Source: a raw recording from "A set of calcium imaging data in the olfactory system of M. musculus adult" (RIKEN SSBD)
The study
The authors use in vivo two-photon GCaMP imaging at several stages of the adult mouse olfactory system (sensory neurons, their axon terminals in glomeruli, mitral/tufted cells) to compare activity during nasal airflow and during odors at several dilutions.

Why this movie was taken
It is one recording of a series pairing two odors (benzaldehyde, valeraldehyde) with periodic or continuous airflow. Here: olfactory bulb mitral/tufted cells, probably dendrites in glomeruli (inferred); valeraldehyde 1:100; periodic airflow, one artificial sniff per 0.6 s (both inferred from file labels, the sniff period also from the series' signals). GCaMP variant not recorded; brighter means more calcium. Both panels show the same 509 x 24 µm strip, 0.66 µm per pixel. Top: gray fluorescence, fixed contrast, lightly smoothed. Bottom: dF/F against the mean of 47-52 s, 4 µm blur: black no change, red +30%, yellow +80%, white +150% or more, blue -25%, cyan -50%. 207 frames, 0.106 s apart, each the mean of 3 scans, covering 47.0-68.8 s of a 76 s recording. Stimulus times are not recorded; odor onset near 54 s is only inferred from sampled trials of the series. Detector offset not subtracted; no motion or bleaching correction.

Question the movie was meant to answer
Does calcium in mitral/tufted cells change with the odor or with the airflow pulses, and if so where along the strip, when, and in which direction?

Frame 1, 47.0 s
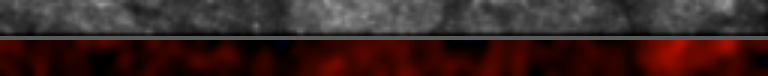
Mitral and tufted cells are the olfactory bulb's output neurons. Each usually sends one apical dendrite into a single glomerulus, where sensory axons carrying one receptor type release glutamate onto it, while periglomerular and granule cell inhibition shapes what the cell passes to cortex. Depolarisation admits calcium through glutamate receptors and voltage-gated channels, and GCaMP reports it, blurred by its decay over a few tenths of a second or more. In other work, airflow alone can drive this pathway, partly because sensory neurons respond to mechanical pressure [PMC13116878]. The experiment therefore asks whether valeraldehyde adds to, replaces or suppresses activity locked to the 0.6 s airflow pulses.

The strip probably crosses several glomeruli: patches of textured neuropil, brightest near the middle, are separated by darker gaps. Resting brightness also depends on GCaMP expression and focus, so it does not rank their activity.

Before the presumed odor, calcium is already uneven. The patch nearest one end stands about 13% above its own 47–52 s mean, with spots above 20%, while the others sit about 5–8% above theirs. That dendritic tuft may be near the peak of an airflow response, but one frame cannot separate this from spontaneous activity or slow drift; recurrence every 0.6 s would support it.

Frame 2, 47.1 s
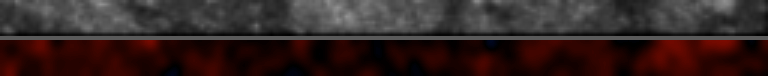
The dendritic tuft near one end still holds more calcium than its own 47–52 s average, although slightly less than 0.1 s ago. Two successive frames, each averaged from separate scans, show the rise over the same patch about 65 µm wide, so detector noise is an unlikely cause. That width fits a single mouse glomerulus, where mitral and tufted cells share sensory input and are coupled to one another, so their dendrites tend to rise together. A slow fall would also suit calcium clearance and GCaMP unbinding, which usually outlast one frame, but drift in focus could look the same.

The central tuft has slipped from slightly above its mean to about its mean, while small spots toward the opposite end rose a little. These changes are close to frame-to-frame flicker, so they do not yet show a falling airflow response or inhibition.

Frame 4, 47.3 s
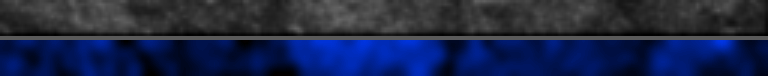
The dendritic tufts lose calcium together, as expected if they are between bouts of excitation. The central and end tufts fall equally fast, each losing about 20 percentage points between 47.1 and 47.3 s. The central one passes below its mean sooner only because it started nearer to it. By 47.3 s the central tuft averages about 16% below its mean, the end tuft about 11%, and the remaining neuropil dips less. The central drop stops at that tuft's borders, about 100 µm apart, and the gaps beside it change less, so the fall is probably neural, although a small focus shift could contribute.

Probably glutamate release from sensory axons has paused and calcium is being cleared, perhaps helped by periglomerular inhibition. Being below the mean does not itself show suppression, because the 47–52 s mean would include any airflow peaks. The earlier slip in the central tuft, which I treated as flicker, may have been the start of this decline. A rebound within the 0.6 s cycle would tie it to airflow.

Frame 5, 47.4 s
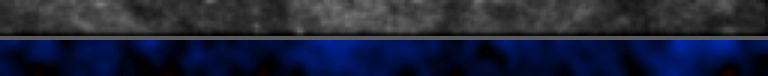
The dendritic tufts have begun to regain calcium, but unevenly. Within 0.1 s the central tuft's deficit halves, from about 16% to 8%, while the compact patch of neuropil beyond its gap recovers about two thirds of its dip. Clearance can only lower calcium, so if this is neural, new entry now outpaces removal, probably because sensory axons have resumed glutamate release or local inhibition has eased. The end tuft recovers little and is now about as far below its mean as the central one.

In other work, glomeruli differ in their onset times relative to inhalation by tens of milliseconds [PMC8059884], and the end tuft's lag of about one frame in this cycle would fit that. One cycle cannot show that the order is fixed. The whole dip and turn took only 0.2–0.3 s, which is quick for GCaMP, so a brief tissue movement could contribute. No tuft has yet risen clearly above its mean, so the airflow cycle remains unproven.

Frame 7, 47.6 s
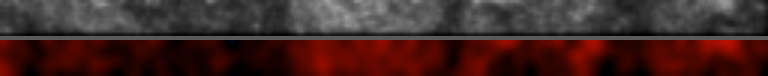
The tufts now gain calcium together, swinging from below their means at 47.4 s to above them by 47.5 s. Most of the rise takes one frame, and by 47.6 s it is slowing, with the central and end tufts and the neuropil between them averaging about 10–13% above their means and local spots reaching about 20%. A fast rise that then slows fits a burst of glutamate from sensory axons opening calcium entry in the dendrites, probably driven by the next airflow pulse since odor is not expected yet.

The high at 47.0 s, trough near 47.3 s and new high at 47.6 s match the 0.6 s pulse period, the rebound needed to favour airflow. One cycle does not prove it. The gap bordering the central tuft barely rises, and small bright landmarks stay in place, arguing against sideways movement but not a focus shift. The tufts cross their means within the same frame, so no one of them clearly leads.

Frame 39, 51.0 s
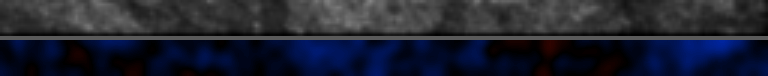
The mitral/tufted dendrites are still being driven once per cycle, several airflow periods later and with about the same strength. Their calcium bottoms near 50.4 s, peaks around 50.6 s and bottoms again at 50.9 s, with the central and end tufts swinging from about 10–15% below their means to about 11–13% above, much as before. The troughs at 47.3 and 50.9 s are six 0.6 s periods apart, so airflow pulses now look the likeliest driver. Glutamate release from sensory axons probably follows each pulse, with little sign so far of adaptation.

By 51.0 s calcium is climbing again: the neuropil between the central and end tufts is near its mean, the central tuft is partly recovered and the end tuft lags. Across these cycles the tufts turn within about one frame of each other, so any fixed order is finer than this recording resolves cycle by cycle. The gap beside the central tuft pulses weakly and in the same phase, as out-of-focus light or sparse dendrites there would. Tissue does not visibly shift sideways with the pulses, which favours neural activity, although a small focus change remains possible.

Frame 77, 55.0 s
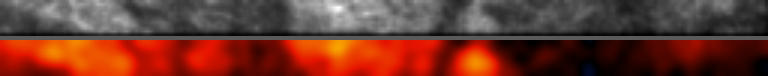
Valeraldehyde has probably arrived, and output-neuron dendrites now respond far more strongly than to airflow alone, in a glomerulus-specific pattern. The tufts at the end opposite the earlier end tuft respond first. Their calcium leaps between 54.4 and 54.5 s, while the central tuft is still falling, and peaks above 100% near 54.7 s. Such opposite changes argue against a focus shift.

A compact patch about 35 µm wide beyond the central gap follows, reaching roughly 100%, then the central tuft at about 80% by 54.8 s. The central trough falls six airflow periods after that at 50.9 s, so odor probably amplifies its pulse-locked drive, while the opposite end fires earlier in the cycle, perhaps through more sensitive receptors.

The end tuft reaches only about 30%. Neuropil between it and the compact patch stays near or below its mean, possibly held down by inhibition between glomeruli. By 55.0 s the responding tufts are falling but remain 30–50% up, probably because drive is waning between pulses.

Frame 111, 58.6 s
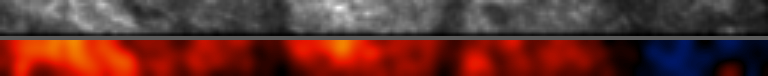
Valeraldehyde still drives the responding output-neuron dendrites every 0.6 s, but the glomeruli adapt differently. The far-end tufts keep peaks of about 105–110% in each cycle. The central tuft instead climbs to about 110% on the second burst, near 55.4 s, then fades to about 60% by 58.4 s, and the compact patch slips from about 95% to 70%. In other work, glutamate input to these dendrites adapts in some glomeruli and not others, and their calcium follows it [PMC8059884], so waning sensory drive is a likely cause. The far-end tufts again rise first, between 58.1 and 58.2 s, and the central tuft peaks last. Its trough at 58.1 s keeps the 0.6 s rhythm, so odor probably adds to airflow-timed drive, though odor arriving in pulses would give the same rhythm.

The neuropil beyond the compact patch joins late, climbing to nearly 30% during the second burst and then staying about 15–30% above its mean. This weakens my suggestion that inhibition simply holds it down. Its remaining swing is only a few percent and is highest when the central tuft is lowest. Late-arriving excitation, or pulse-timed inhibition, could explain this inverted phase.

The end tuft peaks near 40% on the second burst, then loses that response over a few cycles and now swings about 8% either side of its mean. Its troughs are no deeper than before odor, so weakened drive is as plausible as active suppression.

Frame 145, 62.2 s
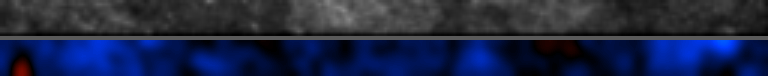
Valeraldehyde's strong drive ends after the burst near 60.1 s, and airflow-locked activity returns unevenly. The odor has probably been switched off, since separate glomeruli lose their bursts together. The far-end tufts and compact patch stay at or below their pre-odor means from about 61 s, by roughly 5–15%, with only weak pulses. A small spot at the far end's outer edge, perhaps one cell, remains about 20% up. The central tuft, whose odor peaks had faded to about 50%, still follows the airflow. It reaches about 25% above its mean at 60.9 and 61.4 s, higher than its usual pre-odor peaks, then about 14% at 62.0 s, and is below its mean by 62.2 s.

The neuropil beyond the compact patch gains calcium as its neighbour falls silent, from about 15% late in odor to nearly 30% at 60.7 and 61.3 s, then fades to its mean by 62.2 s. Its peaks now come about one frame before the central tuft's rather than opposite to them. Release from inhibition by neighbouring glomeruli, or lingering glutamate release, could produce this offset response.

Lingering periglomerular inhibition or weaker sensory release could explain the depression elsewhere. In other work, suppressed mitral/tufted calcium nearly always accompanies reduced glutamate [PMC8059884], favouring the latter. The end tuft had lost its odor response yet now cycles about 5–17% below its mean, so depression does not simply track odor response; focus drift may add to it. Uniform bleaching fits poorly with the central peaks.

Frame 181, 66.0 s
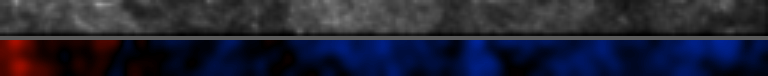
The far-end tufts are back on the shared airflow rhythm, so the depression has lifted where the odor response was strongest. They barely pulsed near 61.5 s, yet by 62.5 s they swing from 14% below their means to slightly above, and later from about 12% below to 8% above, as large as before odor. Recovery within about a second favours fading inhibition or restored glutamate release over lasting bleaching. The compact patch recovers less, staying below its mean with a pulse well under its pre-odor size.

The central tuft now peaks only near its mean and falls about 15–20% below it between pulses. Its swing is roughly a quarter smaller than before odor as well as lower, so its airflow drive is probably weaker and not merely resting on a lower baseline. Adaptation, late inhibition, slow focus drift or some bleaching could contribute, but the far-end troughs are no deeper than before odor, which argues against uniform bleaching. The neuropil beyond the compact patch has lost its raised calcium and now pulses weakly in phase with the others, suggesting that its late excitation was an odor after-effect. The end tuft's peaks climb back from about 8% below its mean to just above it by 65.5 s, which makes permanent loss of drive there unlikely.

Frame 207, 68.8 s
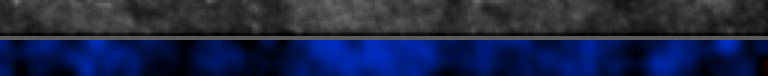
Airflow again paces the output-neuron dendrites, with no sign of the strong odor response. Their calcium bottoms together at 68.3 s, 35 periods of 0.6 s after the first trough at 47.3 s, rises mostly between 68.4 and 68.5 s, peaks near 68.6 s and is well below its mean again by 68.8 s. The low at the end is therefore a between-pulse phase, not new suppression.

The far-end tufts reach about 7% above their means and may still rise slightly ahead of the central tuft, but by far less than during odor. The central tuft swings from about 18% below its mean to about its mean, as it did near 66 s, so the lowered, weaker pulse I described has not eased. Adaptation or inhibition outlasting the odor could sustain it, and local bleaching or focus drift cannot be excluded. The end tuft has regained a clear pulse. The compact patch only approaches its mean, so its recovery remains incomplete.

In this single trial, airflow probably sets the rhythm, while valeraldehyde temporarily scales it differently in each glomerulus.

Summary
Mitral and tufted cell dendrites collect glutamate from sensory axons in glomeruli, and their calcium tracks this drive and local inhibition. From 47.0 to 54.3 s, calcium rose and fell together across the tufts every 0.6 s, averaging within about 20% of its mean, as expected if airflow pulses drive them. Near 54.5 s the far-end tufts jumped to above 100%, the compact patch followed at nearly 100%, and the central tuft reached about 70%, then 110% on the next burst. Ten bursts followed until about 60.5 s. The far-end tufts kept their peak height, while the central tuft faded to about 50%, the compact patch to about 65%, and the end tuft's early 30–40% response disappeared within a few cycles. Far-end calcium stayed well above its mean between bursts, so drive or GCaMP decay carried over. As the odor response ended, the neuropil beyond the compact patch and the central tuft showed two rises of about 25% (60.7–61.4 s). Far-end calcium fell 5–15% below its mean from 61.0 s with weak pulses, then regained its rhythm by about 62.5 s. The central pulse stayed lower and smaller to the end. At 68.8 s the tufts are simply between pulses.

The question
The movie answers it largely. Calcium changes with both presumed stimuli. A 0.6 s rhythm runs through the strip before and after odor, and a companion recording with continuous airflow and benzaldehyde lacks it before odor, so airflow is the likely pacemaker. Valeraldehyde probably scales calcium upward from 54.5 to 60.5 s, strongly in the far-end tufts, compact patch and central tuft, moderately in the neuropil beyond the patch, and briefly in the end tuft. Odor responses also pulse every 0.6 s under continuous airflow, so pulsed odor delivery may itself time the bursts. Afterward several regions fall below their pre-odor means. Timing and place are clear, but cause is not: stimulus times are missing, there is no odorless trial, and focus change could contribute to small swings. The uncorrected detector offset means percentages are probably underestimates.

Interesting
1. After odor, the end tuft and compact patch sat below their means (61–64 s), as they did in a repeat trial. The far-end tufts were also about 10% low here from 61 to 62 s, but not in the repeat. Weaker sensory release, presynaptic inhibition or lingering periglomerular inhibition could explain this. I am fairly confident of the end-tuft and compact depression, not of the far-end depression or the mechanism. Imaging sensory terminals in the same glomeruli, with and without GABA-B block, would help separate these.

2. Far-end tufts led the central tuft by about 0.09 s in odor cycles, here and in the repeat, but by about 0.02 s or less without odor. Receptor sensitivity, odor absorption along the airflow path or the mix of tufted and mitral dendrites could set this phase. Confidence is fairly high for the shift, low for its cause. Faster imaging across several dilutions would test it.

3. Neuropil beyond the compact patch stayed near its mean on the first burst, rose to nearly 30% on the second, pulsed weakly in opposite phase to the central tuft, and surged again at odor offset. The repeat trial shows the late rise and opposite phase. It may receive delayed excitation, or inhibition timed by its neighbours. Confidence is moderate in the pattern and low in the mechanism. Repeated trials with a calcium-insensitive second label, then silencing of periglomerular cells, would test this.

